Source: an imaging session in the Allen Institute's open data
# A motor cortex neuron that answers its reward more strongly than it asks for it

For 18 minutes, one neuron in a mouse's motor cortex controlled a water spout. When the cell was active, the spout stepped toward the mouth. The arrangement is meant to make neural activity come first and reward second. This cell mostly worked in the opposite order. It was least active early in each trial, stirred as the spout drew near, and peaked only after the water had arrived.

Its neighbours help to explain why. Nine of them grew more active as the spout approached, however long that took, and most rose further at delivery. Four others ignored the approach and gave a sharp burst when water was released. The controlling cell shared features of both groups, and the session gave no convincing sign that it learned anything new. Success in fact fell from 96% to 42% of trials, probably in part because the image was fading.

## The circuit and the task

The cells lay 125 µm deep in primary motor cortex, near the top of layer 2/3. Neurons in this layer combine sensory and long-range input, excite one another, and drive the deeper cells that send commands out of the cortex. In other work with this task, mice raised the activity of a chosen layer 2/3 neuron within tens of trials, while most surrounding cells changed little (Daie and colleagues, 2026, preprint).

The mouse was a 15-week-old male carrying the red calcium indicator jRGECO1a in cortical neurons. It had also received a virus intended to put a green indicator into the cholinergic axons that reach cortex from the basal forebrain. The records do not say which colour supplied the signals, and the listed laser wavelength suits green better. I treat them as cortical cell bodies, because many had stable baselines and rare events of their own. Nothing below should be read as a measurement of acetylcholine. The animal's earlier training is unknown.

The experimenter picked 39 distinct cells, which were imaged about 19 times a second. One was the "conditioned cell". After a start tone, its fluorescence above a fixed threshold advanced the spout in steps of about 0.7 mm, with a delay of roughly 0.1 s. Nine steps within ten seconds brought the spout into position, and the next lick released water. The spout withdrew as the next trial began. The mouse succeeded on 67 of 101 completed trials, with a median of 6.3 s from tone to arrival. Activity is given below as a percentage of each cell's baseline fluorescence.

## Water recruits the circuit; the start tone does not

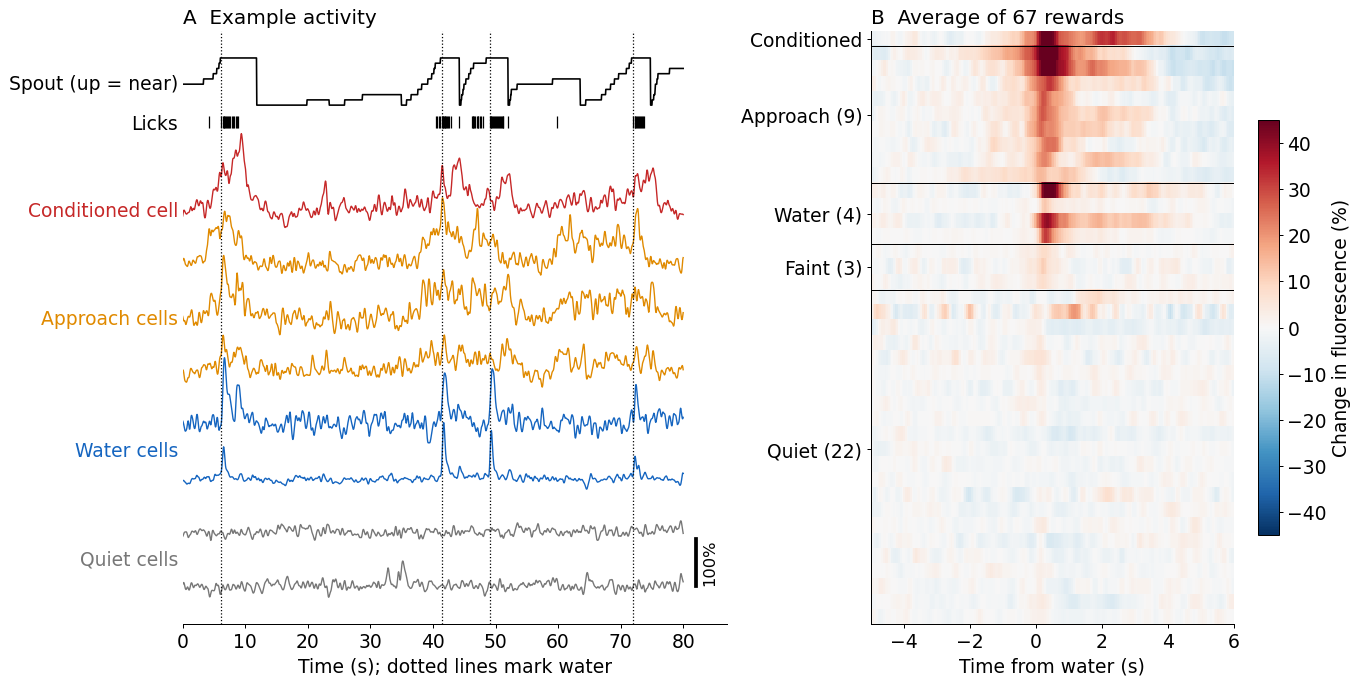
Seventeen of the 39 cells brightened just after water delivery, by more than chance alignment would produce. Fourteen did so clearly, with average rises of 8% to about 50%, and all 14 responded in both odd and even trials. The other three had faint responses that could come from surrounding tissue.

The clear responders fell into two groups, apart from the conditioned cell. Nine were already rising in the second before water, and I call them approach cells. Four rose only at delivery, and I call them water cells (panel A shows unusually large bursts). The names describe timing and do not imply separate cell types. Eight approach cells also jumped around delivery, lifting their group a further 19 percentage points.

The tone excited no cell significantly on trials following a miss, when no reward response lingered to obscure it. No cell responded reliably when time ran out, either. In this sample, failure showed up only as the absence of the reward response.

The remaining 22 cells did not rise at delivery, and their average change was within 1% of zero. They were about as bright as the responders, and most were plainly alive: 18 produced at least three distinct calcium events. But the typical one produced only five in the whole session, and they were barely correlated with each other (median 0.07). These quiet cells show that the reward response was not a glow spread over the whole image. They also suggest that whatever input arrives with water pushes only a subset of neurons to fire strongly. The proportions are no census: all 14 clear responders came among the first 17 cells listed, suggesting selection by earlier activity.

## Approach cells follow the spout, not the clock

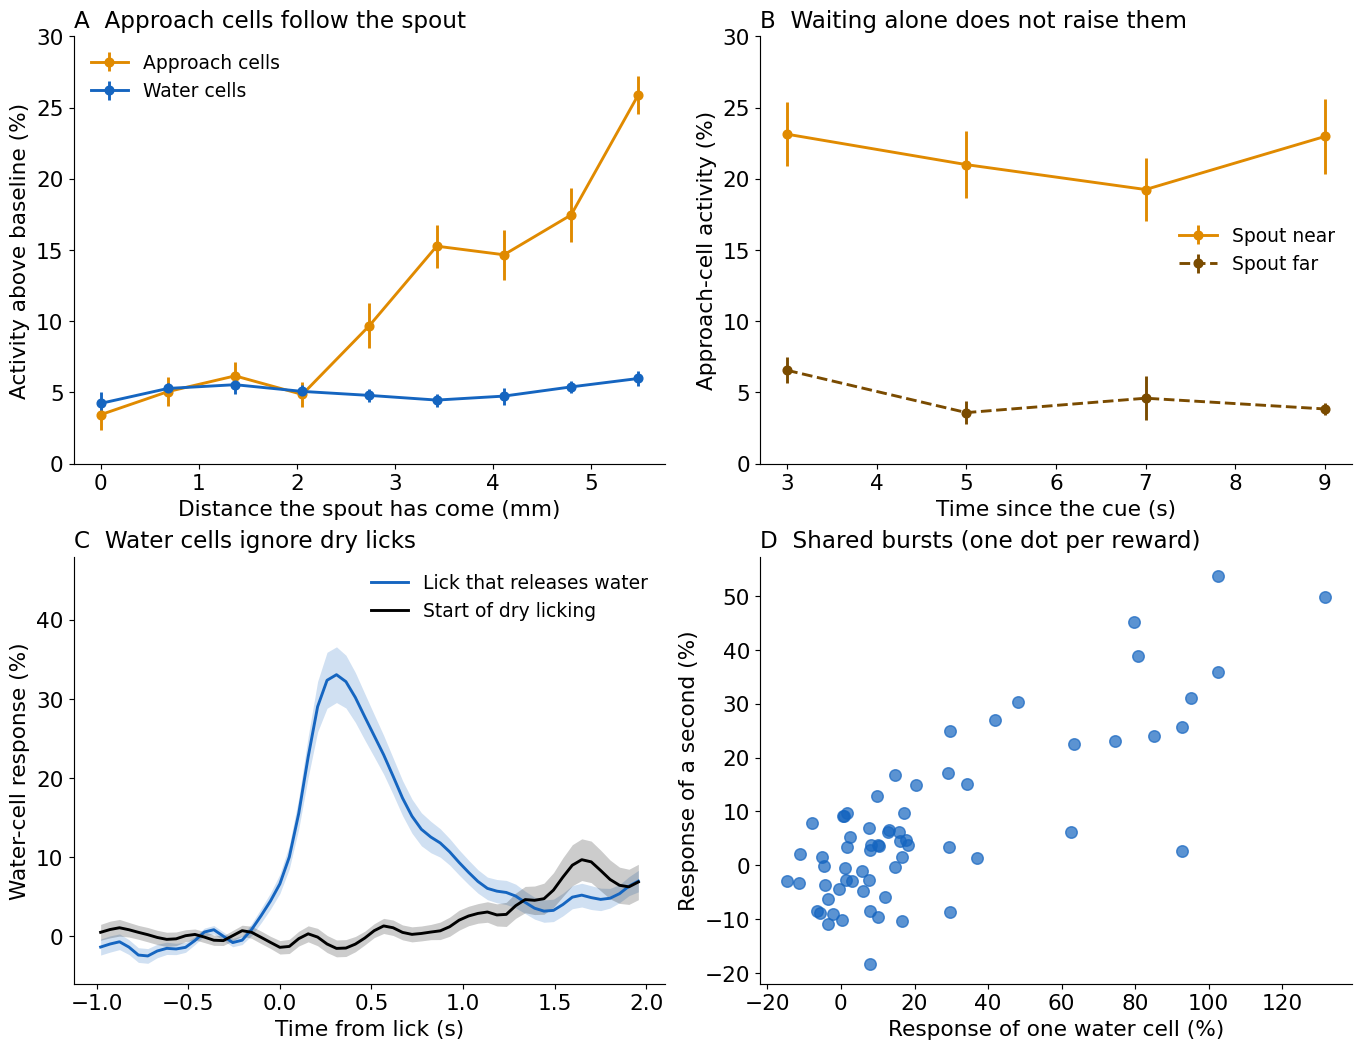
Activity that ramps up before a reward could reflect elapsed time or progress toward the goal. Here the two came apart, because the spout advanced quickly on some trials and stalled on others.

The approach cells followed progress (panels A and B; error bars and shading are standard errors). They stayed about 5% above baseline for the first 2 mm of travel, then climbed to 26% with one step to go. With the spout far away they sat at 5% early in the trial and 4% late. With it near they sat at 22% early and 21% late. Each step added 2.6 points (95% interval 2.2 to 3.1), whereas each second of waiting added nothing measurable.

The relation held, at 1.6 points per step, on missed trials, which played no part in defining the group. A small effect of time may also have been present on those trials. The relation also held before the tongue first touched the spout, though at about half the strength.

Cause could run either way, because these cells were correlated with the cell that moved the spout. The end of a missed trial offers a partial test, since the apparatus then withdraws the spout regardless of what the brain is doing. After 12 near misses, withdrawal was followed by a fall from 26% to 15%, about twice the unprompted decay from such a level. After 22 misses in which the spout had stayed farther away, activity did not change.

The probable mechanism is that the mouse senses the spout coming and starts to reach for it. In the published task, the whiskers feel a pole attached to it. This mouse licked before the spout was in position on 63 of 67 successful trials, and the approach cells rose by 9 points when such dry licking began. They may therefore carry touch, mouth movement, posture or readiness to lick.

## Water cells tell a paid lick from a dry one

The four water cells were flat throughout the approach. At delivery their average reached half its height in about 0.1 s, peaked about 35% above its previous level at 0.2 to 0.3 s, and was back to half by about 0.6 s (panel C). One of the four kept a smaller plateau for several seconds.

Touching the spout was not enough. The lick that released water raised these cells by 28 points over the following half second or so. The start of 60 dry licking bouts changed them by 0 points, with a standard error of 1. The 38 most vigorous dry bouts also did nothing, although even they contained somewhat fewer licks than drinking did. The late rise in the dry-lick curve comes at a time when some of those bouts had gone on to earn water.

Nor was the trigger the spout's final step. When the mouse was slow to lick after the spout arrived, the burst was delayed too, and kept its timing relative to the water.

The burst showed no steady decline, averaging 33%, 30%, 43% and 27% above baseline across the four quarters of the session. Reward responses in motor cortex are known, and in a classical conditioning study those of pyramidal neurons habituated, though over a week rather than minutes (Lee and colleagues, 2022).

A fast input tied to delivery is the likely cause. It could signal water on the tongue, the click of the valve, or the switch from probing to drinking. Water was never given unexpectedly or withheld from a successful lick, so these cannot be separated from a signal of reward value.

## Identical rewards produce very different bursts

Each reward opened the valve for the same time, yet one water cell mixed mostly small responses with a few very large ones. On 12 of the 67 rewards it jumped by 63% to 132%. On the rest its median response was 8%, with several of intermediate size. The large bursts were scattered from the first trial to the ninetieth.

When this cell burst, the other three water cells were stronger too. One gave 30% on those trials and 2% otherwise, and the two cells' responses correlated at 0.80 (panel D). That pair might share some light if they lie close together, but the other five pairs also correlated, at 0.43 to 0.49. The average over all pairs was 0.52, whereas shuffling trials never gave more than 0.18. The approach group's jump at delivery also varied with the water group's, correlating at 0.56. The quiet cells differed by only about 1 point between large-burst trials and the rest.

Away from rewards and licking the two groups differed. The approach cells kept fluctuating together, with a median correlation of 0.31 against 0.45 over the whole session. The water cells' correlation fell from 0.39 to 0.08, partly because they were then so inactive that noise dominated their signals. The approach cells thus seem to share a continuously varying drive, while a brief, variable input at delivery probably reaches both groups. A firing threshold, perhaps sharpened by mutual excitation, could turn modest variation in that input into occasional large bursts.

What sets the size is unresolved. Bursts tended to be larger when the spout had arrived in a rush (rank correlation 0.29), and when the mouse went on to drink for longer (0.33). They did not depend on the length of the trial or on a preceding miss. These weak trends emerged among many comparisons and are only leads. Basal forebrain cholinergic neurons respond to reward, and more strongly when it is surprising (Hegedüs and colleagues, 2022). That they scale these bursts is a guess, which this mouse's labelled axons could in principle test.

## The conditioned cell is most active when it can earn nothing

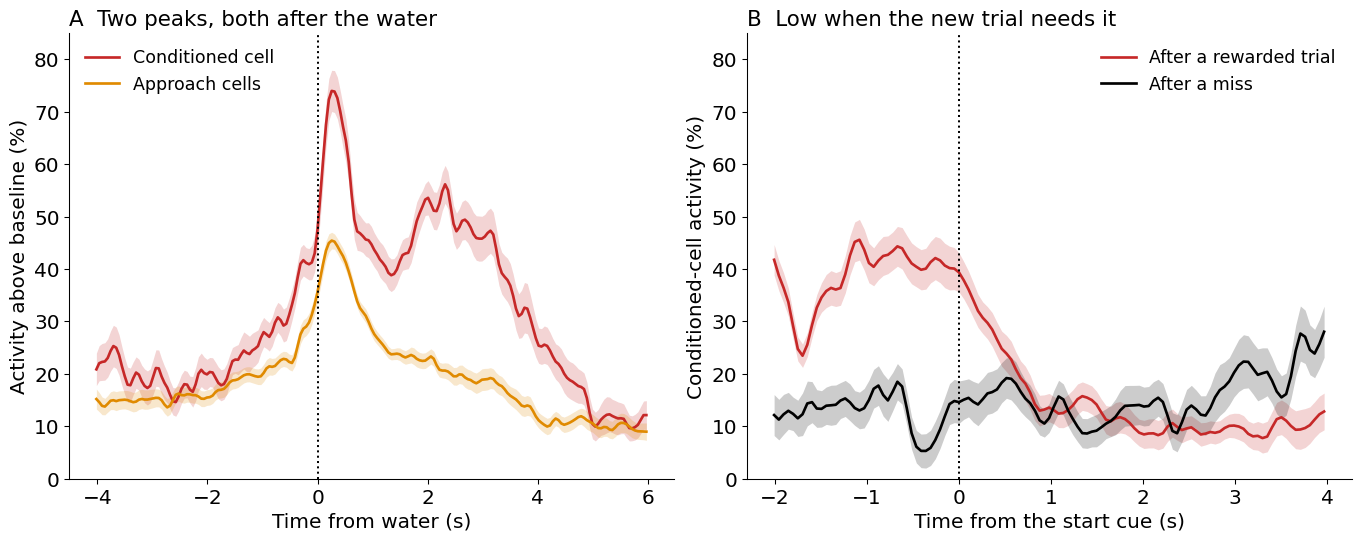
The conditioned cell averaged 12% above baseline one to three seconds after the tone. That may be by design: Daie and colleagues chose cells that responded weakly at trial start. The cell reached 34% in the last second before water, a rise that the task partly guarantees, since the spout cannot arrive without one. Then it nearly doubled, to 66% just after delivery.

The three seconds after water made up 19% of the session but held 54% of the cell's above-threshold signal. The periods in which it could earn reward made up 71% of the session and held only 29%. Only the tail of the reward response was of use, when it spilled into the start of the next trial.

Unlike the approach cells as a group, the conditioned cell had a second peak, about 2.3 s after water (panel A). It dipped to 41% during drinking and recovered to 51%, doing so on 45 of 67 rewards. When licking stopped, the approach cells dropped from 25% to 16%, while the conditioned cell stayed high, at 45% before and 50% after. It also failed to rise when dry licking began. It is therefore not simply a licking cell. Its late activity might accompany swallowing or another movement that follows drinking, but that is a guess.

After rewarded trials the cell fell from 41% to 11% across the next tone (panel B); after misses it was already low and did not change. The fall was tied to the new trial. Whether that began about 3 s after water or later, the cell held steady through the preceding second and then dropped, by 31 and 20 points respectively. Withdrawal of the spout or the tone itself therefore probably ends this activity. The notch before the tone reflects a task rule that waits for the cell to fall briefly below threshold.

The other 13 clear responders predicted half of the cell's variance over held-out half-second intervals, although reward timing and spout position alone predicted 37%. Its correlation with the approach group was 0.63 overall and 0.39 away from rewards and licks.

This suggests a feedback loop that needs no new learning. A nearer spout engages the approach circuit, that circuit lifts the conditioned cell, and the cell brings the spout nearer still. The loop is a hypothesis with mixed support. The conditioned cell rose with spout position across all trials, but within single trials elapsed time described it better than position did.

## Approach cells brighten when the brain shifts

The approach cells had a striking correlation, 0.61, with tiny sideways shifts of the brain along one axis, typically about 0.3 µm. The correlation was still 0.49 away from rewards and recorded licks. The water cells followed the shifts much less (0.28).

Such a result could mean that cells were merely sliding in and out of the measured regions. Three things argue against that, without excluding some optical contribution. The shifts were tiny beside a cell body, yet the cells brightened by about 30% per micrometre. All nine brightened with the same direction of shift, while equally bright quiet cells did not. And larger shifts along the other axis and in depth correlated with them at only about 0.2.

More probably, an unmeasured movement of the jaw or body both displaces the brain and engages these neurons. Arousal may contribute as well, since cholinergic and noradrenergic axons across cortex follow movement and arousal together (Collins and colleagues, 2023). Licks, task events and brain displacement did not account for all the shared activity: allowing for them reduced the median correlation among the 14 responders from 0.39 to 0.21. The remainder could reflect local connections or other movements.

## Success fell, but the cell did not give up

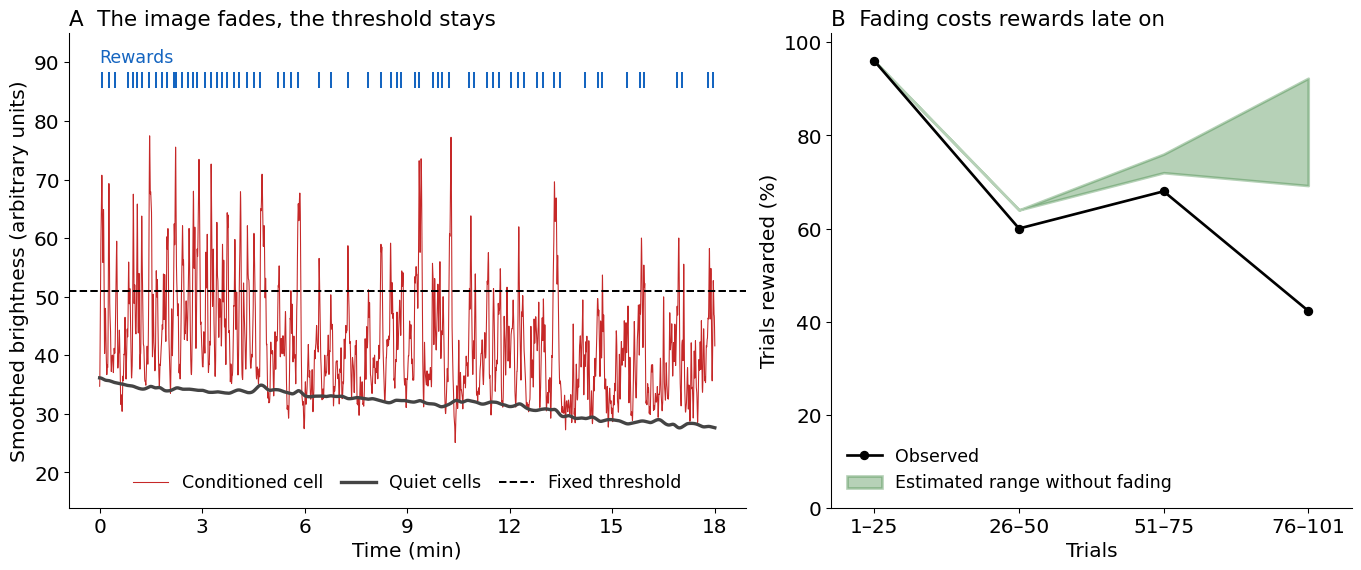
The mouse won 24 of its first 25 trials and only 11 of its last 26. That looks like satiety or lost interest. Yet it still licked promptly when the spout arrived, with a median delay of 0.17 s late against 0.10 s early. The approach cells were as active at reward as before.

What did change was the brightness of the whole image. The quiet cells dimmed by 17% between the first and last quarters, perhaps through bleaching, while the threshold stayed fixed. Early on, the conditioned cell needed to rise 32% above its baseline to move the spout. By the end it needed 61%.

Once the fading is allowed for, the cell's average level during trials was about the same in the last quarter as in the first. Replaying its recorded signal at the original brightness gives an estimated 18 to 24 successes in the last 26 trials; the upper figure is generous, because scaling the signal up also amplifies its noise. Fading does not explain everything. Success had already dropped to 15 of 25 in the second quarter, when the image had dimmed by only 4%, and the replay rescues just one of those misses. That earlier dip probably reflects a real lull in the cell's activity.

Evidence for learning is weak. Measured against its own falling baseline, the cell's activity during trials rose from 10% to 15%, a borderline trend. Measured against the brightness of the other cells, it showed no significant trend. Its response to water shrank somewhat, from 71% to 53%.

The link between cell and spout was also noisy. During trials, three quarters of the frames that crossed threshold did so while the surrounding half second averaged below it. Smoothing the signal over a quarter of a second removes about two thirds of the drive to the spout. The cell's slow activity set the odds of a step, and measurement noise often decided the moment. Such feedback may offer little from which to learn.

## What this session suggests

In this one mouse, a patch of upper motor cortex carried overlapping signals for getting close to water and getting it. One group of cells followed the approaching spout, and probably the animal's movements, then rose again at delivery. A smaller group marked delivery with a shared and highly variable burst. The conditioned cell showed both patterns and stayed active until the next trial began. The likeliest account is that the spout was driven by activity the circuit already produced for approaching and drinking, with help from noise. A high success rate in a brain-computer interface need not mean that the controlling neuron is learning, and a falling one need not mean that it has stopped responding.

